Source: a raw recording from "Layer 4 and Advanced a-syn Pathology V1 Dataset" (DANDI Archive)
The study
Alpha-synuclein preformed fibrils, which seed Lewy-like aggregates, were injected into mouse primary visual cortex (V1), and neuronal calcium was imaged there in vivo, in layer 4 at 3-6 months after injection and in a second mouse line at a more advanced stage.

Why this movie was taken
It is one of many runs collected to follow V1 activity over months; it was not picked for what it shows. It is a spontaneous activity run at 3 months in a live Scnn1a-Cre:GCaMP8s mouse; the file does not say whether this mouse got fibrils or was a control. GCaMP8s, mainly in layer 4 excitatory neurons, brightens when they fire; it does not label aggregates. Left: two-photon fluorescence, fixed contrast. Right: the same field as dF/F above each pixel's 30th percentile in the clip, black 0% to white +123%; fine speckle is noise, embossed edges are tissue motion. Imaged at 10 Hz; 4 raw frames averaged per movie frame, so 150 frames about 0.4 s apart cover 0-59.6 s, an excerpt (raw frames 1148-1747 of 3000). Brief events are blurred by averaging. Frames were rigidly aligned; bleaching is uncorrected. Scale not recorded; no stimulus times are given.

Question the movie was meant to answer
Which cells in this field change in calcium signal without a presented stimulus, when, how strongly, and are any changes shared between cells?

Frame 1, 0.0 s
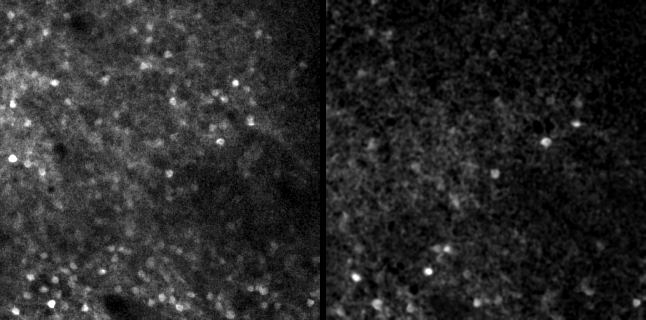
The tissue is primary visual cortex in a live mouse, where Scnn1a-Cre drives GCaMP8s mainly in layer 4 excitatory neurons. These cells receive thalamic input and excite their neighbours and the upper layers, while local inhibition normally keeps their firing sparse. Each burst of spikes lets calcium into the soma, and GCaMP8s reports it by brightening, then dims as calcium is cleared. With no presented stimulus, firing reflects ongoing thalamic and recurrent drive and the animal's arousal state. The run asks which neurons fire on their own and whether they fire together; since the mouse's treatment is unknown, nothing here can be assigned to synuclein pathology.

The clip opens with few cells strongly active but with shared activity already raised. Many somata are visible, scattered through the upper field and crowded along the lower edge, amid hazy neuropil and dark gaps that are probably vessels. Only a handful are well above their own baseline: two compact somata and a weaker neighbouring pair in the lower field, and a few scattered cells in the middle. Several of the brightest raw somata, including one at the lateral edge of the field, show little dF/F, so their brightness probably reflects high indicator content or steady calcium rather than a new burst. The neuropil, which pools local axons and dendrites, sits about 10% above its own baseline over nearly the whole field, most in the lower half, so shared input is probably elevated at this moment. One frame cannot show whether the active cells started together.

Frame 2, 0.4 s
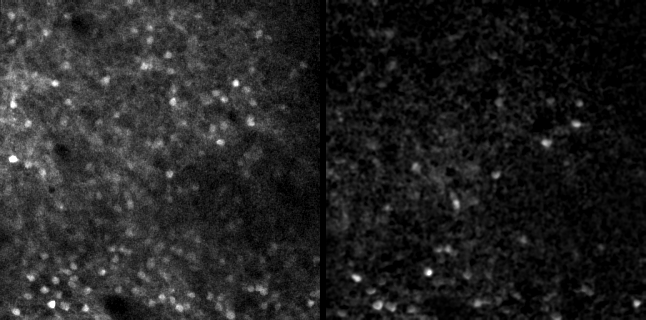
Different cells in the network are on separate time courses rather than firing as one. The two compact lower-field somata stay strongly raised over 0.4 s. GCaMP8s decays within a few hundred milliseconds after a few spikes in other recordings, so these cells are probably still firing or clearing a large calcium load. The weaker neighbouring pair dims, consistent with less spiking and calcium being pumped out. Meanwhile, a soma in the mid-field, only hazy before, becomes a distinct bright spot, and another cell above it sharpens more modestly, so these are candidate new bursts.

The diffuse neuropil signal falls across the whole field while these somata rise, from about 10% to 6% over baseline, which argues against a shared surge in input and suggests that activity in local axons and dendrites is waning. The tissue also shifts slightly, and several somata now have crescent-shaped dF/F edges, so the smaller single-cell changes need later frames to confirm.

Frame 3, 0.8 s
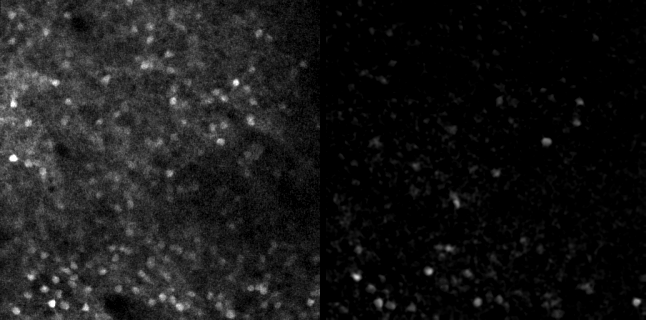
The shared background activity keeps waning while individual neurons stay active. The neuropil signal, which pools calcium from many local axons and dendrites, drops to near its baseline across the whole field, extending the fall seen earlier. The mid-field soma that had just brightened is already dimmer, as expected if a brief burst has ended and calcium is being cleared, and the cell above it also fades. Of the two strong lower-field somata, one dims while the other stays high, so they are not locked together in firing.

Against this decline, a few somata in the crowded lower band become more distinct, but mainly because the haze around them clears: none gains more than about 10% dF/F, so there is no clear new burst. Several dF/F crescents have rounded up, so the tissue has shifted slightly and even these small gains could come from realignment. The neuropil fall is unlikely to be a loss of focus, because inactive somata keep their contrast against it.

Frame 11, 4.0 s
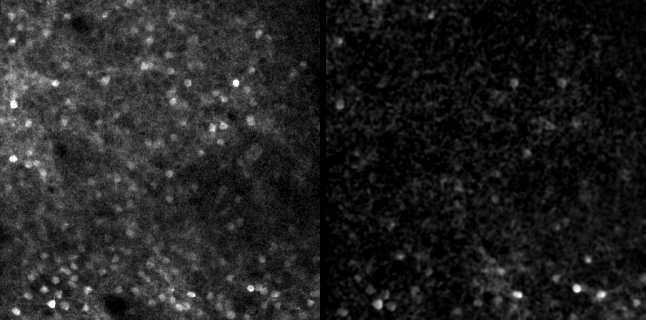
The network passes through a quiet trough and then enters a more active, partly shared state. The decline continues until about 2.0 s, when nearly all somata and neuropil sit close to baseline, including the previously active mid-field soma and the two strong lower-field cells. Two lower-band neurons begin to rise by 2.4 s, and between 2.8 and 3.6 s neuropil lifts across most of the field, most strongly in a patch of the lower band. By 4.0 s several lower-band somata are bright, and one upper mid-field soma has newly appeared.

The active set has therefore largely changed, although one lower-field soma near the edge recovers strongly. The near-simultaneous neuropil rise suggests shared thalamic, recurrent or arousal-linked drive, with only some neurons firing strongly. This rebound argues against bleaching as the cause of the earlier fall. A focus shift could still add to the diffuse rise, but less easily explains the staggered, cell-specific brightening.

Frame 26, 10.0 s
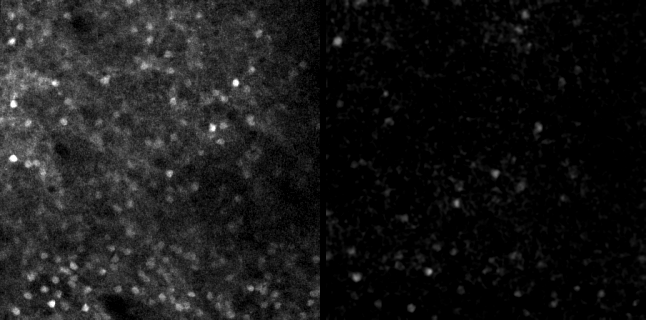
The network holds its shared active state for several more seconds, then drops toward a second quiet trough. Neuropil stays mildly raised through 9.2 s, notably in the lower-band patch, and is low almost everywhere by 10.0 s. This outlasts a single GCaMP8s transient, so it needs renewed input, perhaps a slow arousal or thalamocortical fluctuation.

Within that state, the active cells keep changing. The strong lower-field somata near the far edge fade gradually, while an upper mid-field neuron brightens at 6.0 s and is dim by 7.2 s. Two neighbouring cells near the opposite edge peak together at 8.0 s and fade, suggesting common input or a local connection. One lower-band neuron peaks at 8.8-9.2 s and is dimming by 10.0 s. A mid-field soma is raised repeatedly, and another just below it stands out at 10.0 s despite the neuropil fall. Shared drive therefore probably biases firing without setting each cell's timing. The final drop is probably a real loss of shared activity rather than of focus, since inactive somata keep their contrast while the neuropil around them fades.

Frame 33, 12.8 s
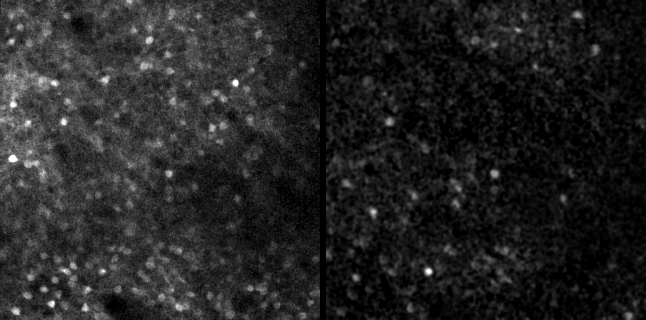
The network leaves its second quiet trough and recruits a new set of neurons as shared activity returns. Until 11.2 s neuropil stays low, yet the mid-field soma brightens to a peak near 10.4-10.8 s and remains raised, as does the cell just below it. One lower-band neuron also stays active and is brighter still from 12.0 s. Signals lasting over 2 s probably need repeated spiking, so the trough reduces population drive without silencing every cell.

By 12.0 s two neighbouring lateral somata and several upper-field cells are newly active. Two more cells between these regions follow at 12.4 s, one of which soon fades. Neuropil rises first in an upper corner, then across most of the field by 12.8 s. This staggered order suggests that activity or incoming drive is spreading, rather than arriving everywhere at once; a focus change could add to the diffuse rise. An upper lateral neuron fades meanwhile, so the shared upswing again does not recruit all cells.

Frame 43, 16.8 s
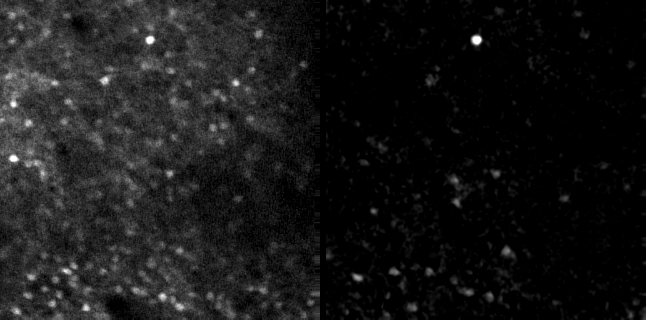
The network sustains its shared active state for about three seconds, with a crest at 14.4 s, while individual neurons take turns. A far-lateral neuron flares at 13.6-14.0 s and is down to about half by 14.8 s. The mid-field soma and the lower-band neuron both dim by 14.0 s, then brighten again together at 14.4 s as neuropil crests and reach their peak at 14.8 s, consistent with a common pulse of thalamic or recurrent input reaching them. Another lower-band cell follows by 15.6 s.

At 15.6 s an upper-field neuron flares from near baseline, reaches the top of the display range within about a second and stays there at 16.8 s, probably through repeated spiking, even as almost everything else goes dark. Its rise against that fall points to cell-specific firing. The darkening has two parts. At 16.4 s somata blur and lose about a quarter of their contrast while neuropil holds steady, and the frame edge becomes jagged, so tissue motion is at work. By 16.8 s neuropil itself has fallen by about a tenth with no further loss of soma contrast, so shared drive probably wanes too, though the motion means this is not clear evidence of silencing.

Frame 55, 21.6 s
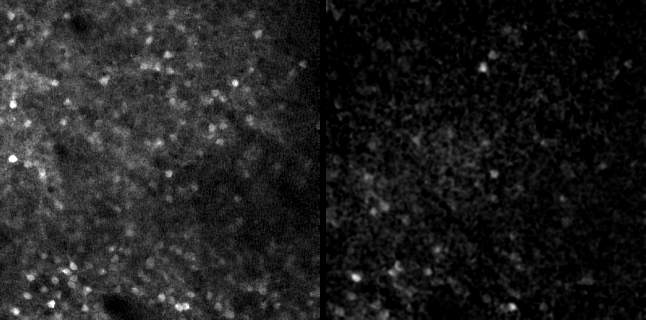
The network stays in a weaker, patchier state, with activity moving into the lower band before mild shared drive returns in the middle of the field. The upper-field neuron fades from 16.8 s and is near baseline by 20.0 s. GCaMP8s would be expected to decay faster than this, so its spiking probably tapered off rather than stopping abruptly.

In the lower band, one soma is raised for most of the interval, with a weaker, blurred signal at 19.2 s. A nearby cell flares at 19.2 s and fades by 20.0 s, when another farther along becomes bright and stays raised. Neuropil lifts mainly around these cells at 19.2-20.0 s, suggesting local recurrent or regional input.

Neuropil falls again by 20.8 s, then rises modestly through the mid-field at 21.6 s as the mid-field soma recovers and two neighbouring upper-field neurons stand out. Crescent-shaped signals show that motion still contributes to some small changes.

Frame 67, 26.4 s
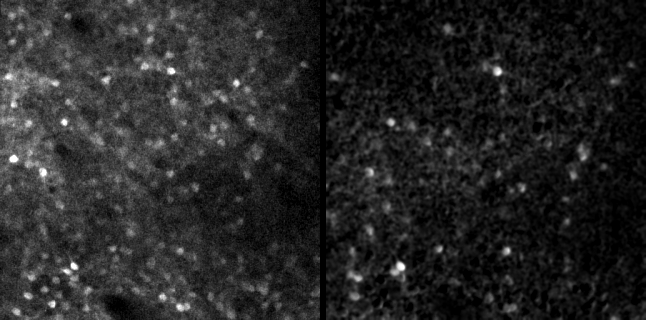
Shared activity wavers through shallow dips, then builds to a broad crest as neurons are recruited one after another. Neuropil eases at 22.0-22.4 s, returns to about its usual level at 23.2 s and dips slightly again at 24.0 s, so the network pauses rather than falling quiet. Meanwhile, one lower-band neuron brightens, remains raised through 26.4 s and is strongest from 25.6 s, probably through repeated spiking. An upper-field neuron instead flares at 22.4-23.2 s, is down to about half by 24.8 s and stays weakly raised, suggesting a burst followed by occasional spikes.

As neuropil lifts from 24.4 s, the lower-band neuron's immediate neighbour joins it, and the mid-field soma peaks at 24.8-25.2 s. The pair may share input or a local connection, but their different onsets argue against strict locking. A lateral neuron and another lower-band cell follow by 25.6 s, and an upper-field neuron flares at 26.4 s as neuropil crests. Shared drive again seems to bias rather than time firing. A blurred far-lateral group also brightens at 26.4 s, but dark rounded dF/F patches suggest that a focus shift may contribute.

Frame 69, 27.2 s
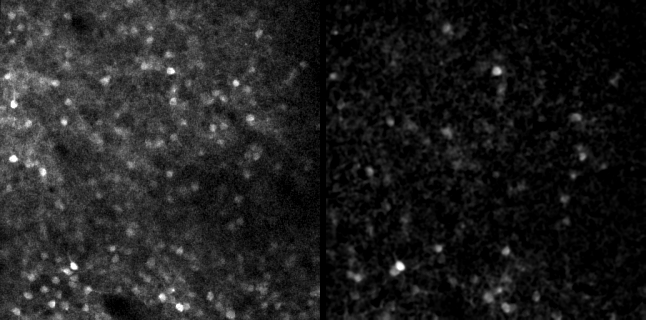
The shared drive slips from its crest within a second, while most of the active neurons carry on. Neuropil is still raised in the middle of the field at 26.8 s and is back to about its usual level by 27.2 s, a fall of roughly 6%, and several weakly raised somata dim with it. The strong lower-band neuron stays bright beside its dimmer neighbour, and the upper-field neuron also remains raised. Both probably keep spiking or are still clearing a large calcium load. A thin process next to the lower-band soma is now visible in dF/F, probably a proximal dendrite sharing its calcium rise.

Recruitment continues against the neuropil fall: by 27.2 s a soma above the far-lateral group and a small cluster farther along the lower band have brightened. The far-lateral group itself shrinks to mainly one compact soma and the dark rounded patches fade, so part of its earlier blurred brightening probably came from a focus or position shift.

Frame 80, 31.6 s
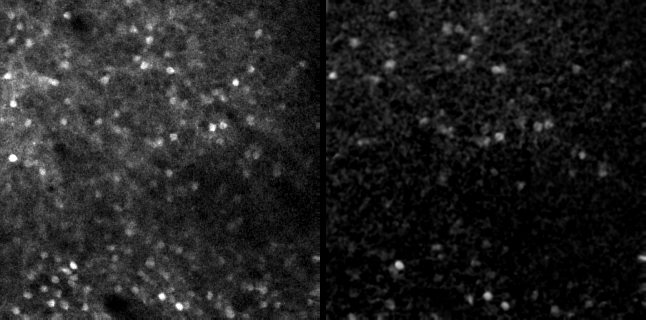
Individual neurons lead this interval, with local recruitment rather than a field-wide surge. The upper-field neuron that flared at 26.4 s peaks near 28.0 s, is still strong at 28.8 s, then fades stepwise by 30.8 s. Its slow fall probably reflects tapering spiking. The persistent lower-band neuron declines later and remains raised at 31.6 s. One soma in the lower-band cluster reaches its peak at 28.0-28.8 s, when neuropil lifts around it, suggesting local recurrent or regional input, and stays strong to about 30 s before dimming.

Recruitment then moves on: an upper-corner neuron flares at 28.8 s, and two adjacent cells beside the upper-field neuron become distinct by 29.6-30.0 s. Most cells are weak by 30.8 s. From 31.2 s neuropil rises in the upper half, to about 10% above its usual level, while the lower half stays at or just below it, and at 31.6 s a mid-field soma and a neighbouring pair brighten. The rise grades away over a broad band rather than stopping at one scan line, and the somata move together by only a fraction of a cell, so this is more likely regional drive than motion during the scan, although a slight tilt of the focal plane cannot be excluded.

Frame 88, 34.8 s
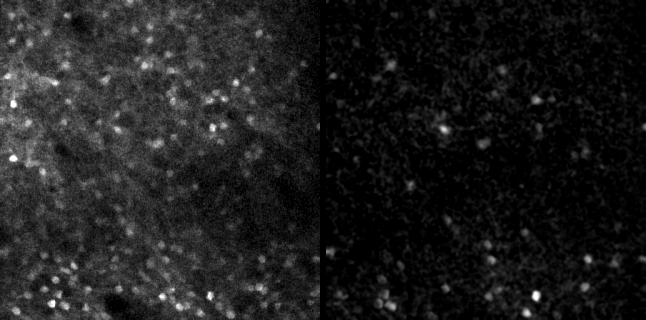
The network hands activity from a long-active neuron to new cells as a rise in shared drive crests and ends. The persistent lower-band neuron stays raised to 32.8 s, then fades to near baseline by 34.4 s; this slow end probably reflects tapering spiking. In the mid-field pair, one cell dims while its neighbour peaks around 32.8-33.6 s, so common input, if present, does not lock their timing.

The upper-half neuropil rise seen at 31.6 s persists and broadens toward the middle, cresting at 33.6-34.0 s about 5% above its usual level, strongest on one side of the field. Lasting over two seconds and spreading, it fits regional drive better than motion. As it falls at 34.4 s, several lower-band neurons in separate clusters flare within 0.8 s, perhaps after crossing threshold on shared recurrent or thalamic input. One stays very strong at 34.8 s while others dim. Another mid-field soma, blurred at 34.4 s, sharpens and brightens by 34.8 s while neuropil falls, suggesting cell-specific firing, though refocusing may contribute.

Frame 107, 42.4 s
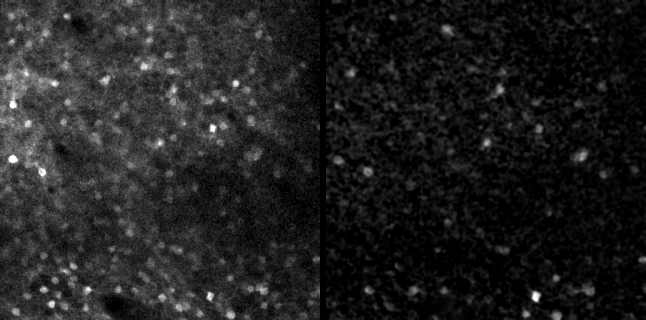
The network moves its activity to new cells again, with little support from field-wide drive. At 35.6 s a mid-field neuron flares among a few already bright ones, and by 36.0 s neuropil has fallen to about 15% below its level at 35.2 s while most of these cells stay raised and the new one begins to dim. They probably keep spiking. Inactive somata hold almost all their contrast through the fall, so a focus change is an unlikely cause and shared activity has probably waned. An upper lateral neuron then flares at 36.8-37.2 s and is weak by 38.0 s, suggesting a short burst. The steadily bright soma at the opposite edge stays raised from 37.2 to 40.0 s, so its high raw brightness does not prevent it from showing transients.

By 40.0 s several separated upper- and mid-field neurons are raised together without a comparable neuropil surge. They may share sparse input, but most soon dim while one mid-field cell peaks at 40.8-41.2 s. The lower-band neuron that was strong at 34.8 s fades by 40.0 s and is very bright again at 42.4 s, probably from a new burst. A lateral soma also lights up at 42.4 s as a ring, consistent with cytoplasmic GCaMP8s excluded from its nucleus.

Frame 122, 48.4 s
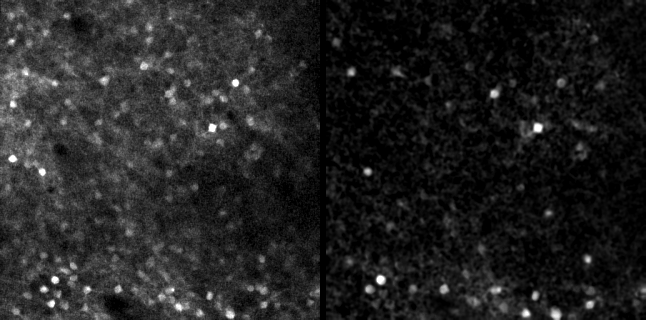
The network sustains activity mainly in a few individual neurons, then shifts recruitment into the lower band. The lateral soma that appeared as a ring flares by 42.8-43.2 s, stays very strong to 46.4 s and is clearly dimmer by 48.4 s, so it probably fired repeatedly before tapering off. Its centre looks filled, perhaps from display saturation or a small focus shift rather than calcium entering the nucleus. The very bright lower-band neuron fades on a similar schedule, whereas another near it peaks at 43.2-44.0 s and declines sooner. All three turned on within about 1.2 s although the lateral soma lies far from the other two, so they may share an input.

A mid-field soma turns on by 45.6 s, dips slightly and is very strong at 48.4 s. Above it, one neuron peaks at 47.2 s and fades as its neighbour brightens. Neuropil lifts in the upper half at 43.2 s, grading away toward the lower band, and eases by 44.4 s; somata barely move then, so this is probably regional drive.

From 46.4 s more lower-band somata become active, and one flares sharply from 47.6 s to 48.4 s with mild local neuropil. This suggests regional or recurrent drive, with each cell still on its own time course.

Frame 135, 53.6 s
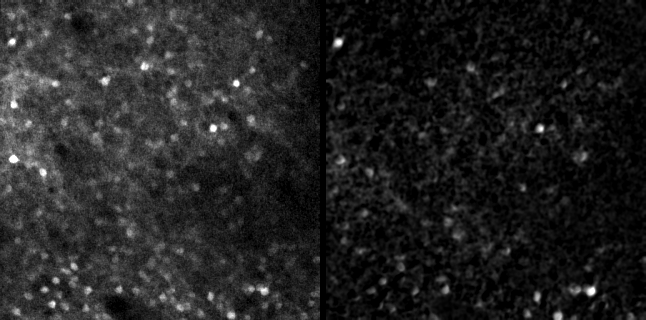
The lower-band activity winds down while a few upper- and mid-field neurons fire again, without a strong field-wide drive. The lower-band neuron that flared at 48.4 s fades stepwise, with a small rebound near 50.4 s, and is weak by 52.8 s. GCaMP8s should clear faster after one burst, so its spiking probably tapered off.

The very strong mid-field soma and the neuron above it both dip by 50.0 s and are bright again at 51.2-52.0 s. The upper cell dims by 52.8 s while the mid-field soma stays raised, so shared input may have re-engaged both without setting how long each fires. A neuron to one side instead peaks at 48.8 s and is still raised, but falling, as they dip.

An upper-corner neuron turns on by 50.4-51.2 s and stays strong to 53.6 s, consistent with repeated spiking. In the lower band, one member of a weakly raised cluster flares at 53.2-53.6 s; it is the neuron that peaked at 43.2-44.0 s, so it is bursting again. Neuropil lifts only mildly from 52.8 s. At 53.6 s somata shift and show crescents, so the smaller rises then may be motion.

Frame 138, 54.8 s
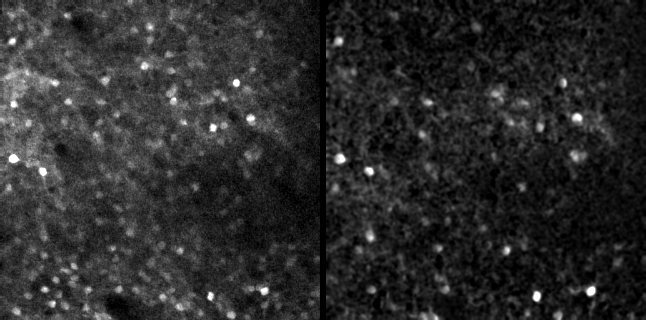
The network recruits neurons in two steps, the second accompanied by the strongest field-wide rise so far. At 54.0 s a soma near the mid-field neuron becomes strongly raised as that long-active neuron dims. The new cell stays bright to 54.8 s, so it is probably firing repeatedly. A second lower-band neuron, the one that was very bright from 42.4 s, climbs to very strong by 54.4 s and joins the cell that flared at 53.6 s. That cell stays bright after the shift that complicated the earlier frame, which supports real firing, while its immediate neighbour fades.

At 54.8 s two neighbouring lateral somata flare: the steadily bright edge soma from a weak signal, and the cell that first appeared as a ring at 42.4 s from a moderate rise already present at 54.0 s. A cell below them and an upper-field neuron also brighten. Neuropil jumps by about 7% in 0.4 s over nearly the whole field, suggesting a pulse of shared thalamic, recurrent or arousal-linked input that boosts already primed cells. The somata stay compact, so motion alone is unlikely to explain these flares. The ring cell and the two lower-band neurons were last strong together at about 43-44 s, so the same separated cells are firing together a second time, probably through a recurring common input.

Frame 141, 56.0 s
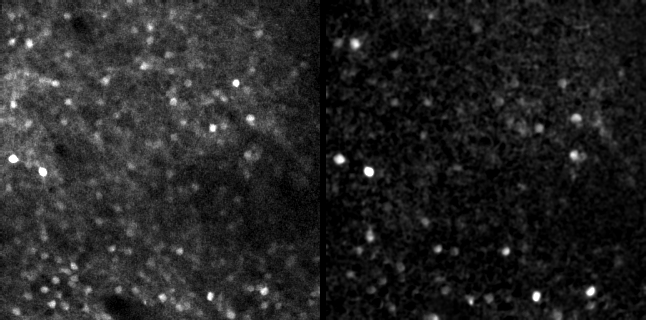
The strong shared rise fades over about a second, but the strongest neurons keep their calcium high. Neuropil holds to 55.2 s, then falls by about 6% by 56.0 s, staying raised mainly in the upper field on the side away from the lateral pair. The upper-field neuron, the cell below the lateral pair and several weaker somata dim with it, as expected if shared drive gave them only a brief boost. The lateral pair outlasts that crest: one member brightens further to 55.6 s and remains very strong at the display ceiling, while the other begins to dim. Both probably spike repeatedly, possibly from common input, but end their bursts separately. The two lower-band neurons also stay strong.

In the upper corner, one neuron fades stepwise as its immediate neighbour turns on at 55.2 s and climbs to 56.0 s. The new cell is distinct in raw fluorescence and rises while neuropil falls, so this is probably cell-specific firing. A mid-field soma dims while one below it strengthens and becomes more compact, though a small focus shift could contribute there.

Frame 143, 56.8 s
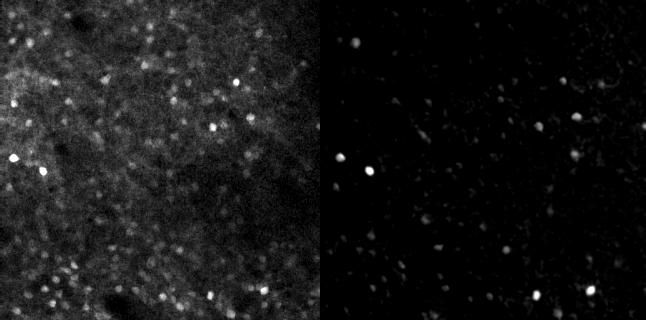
The network drops abruptly from a raised state into a deep trough, and activity narrows to neurons that were already firing strongly. Neuropil, still slightly raised at 56.0 s, is at its usual level by 56.4 s and about 14% lower by 56.8 s, as weakly raised somata across the field fade. Raw fluorescence darkens almost everywhere, but inactive somata lose only about half as much contrast as neuropil loses brightness, so a focus change is unlikely to be the main cause. Shared recurrent or thalamic drive has probably collapsed.

The lateral pair and the two lower-band neurons stay strong, with one lateral cell dimmer. They are probably still spiking or clearing large calcium loads, and their compact somata show that the signal loss is not total. The upper-corner neuron that had climbed to 56.0 s instead dims stepwise, suggesting its burst was brief. In the mid-field, two somata dim only modestly while one below them weakens more, so those cells are still decaying separately. A small spot at the far edge appears by 56.4 s, but a slight tissue shift could have brought it into view.

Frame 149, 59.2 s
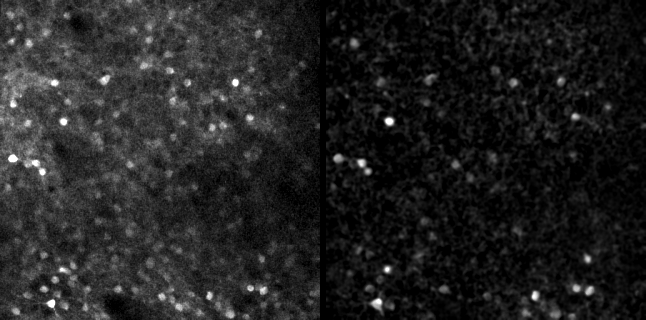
The network leaves the trough by recruiting new neurons as mild shared drive returns. Neuropil is nearly absent until 57.6 s, begins to lift on one side at 58.0 s and covers most of the field by 58.4-59.2 s. A neuron above the lateral pair and two lower-band cells emerge at 58.4 s and strengthen over 0.4-0.8 s, probably as recurrent or thalamic input reaches them while they add spikes. One lower-band cell has a tapered soma with a short extension, probably a proximal dendrite filled with indicator.

The older bursts decline on their own schedules. One of the lateral pair fades stepwise, and a cell between the two flares only at 59.2 s. Likewise, one strong lower-band neuron dims as its neighbour rises, while the other stays bright. Local input may link neighbours, but it does not synchronise them. A slight alignment shift could contribute to the weaker upper-field rises, but less easily explains the compact new flares.

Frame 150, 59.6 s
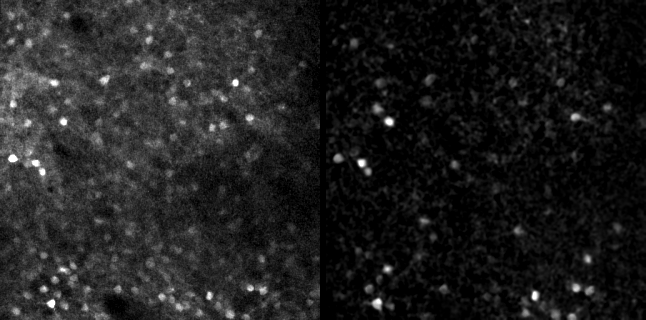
The network's shared drive, having returned to about its usual level, slips back slightly in the last frame, while a few neurons keep firing. Neuropil falls a little over much of the field and several weakly raised upper-field somata dim with it; one frame cannot show whether this is the start of an ebb. The neuron above the lateral pair stays very strong, and a softer soma beside it appears within 0.4 s. That neighbour may have started a burst on shared local input, but it is faint in raw fluorescence and this last frame cannot confirm it. The cell between the lateral pair brightens further, so its flare was probably real firing, while one of the pair dims. In the lower band, one recently recruited cell weakens and the strongest stay high.

Over the minute, shared swings in drive recur and some separated cells burst together more than once, yet most neurons start and stop at their own times. With treatment unknown, this pattern cannot be linked to synuclein.

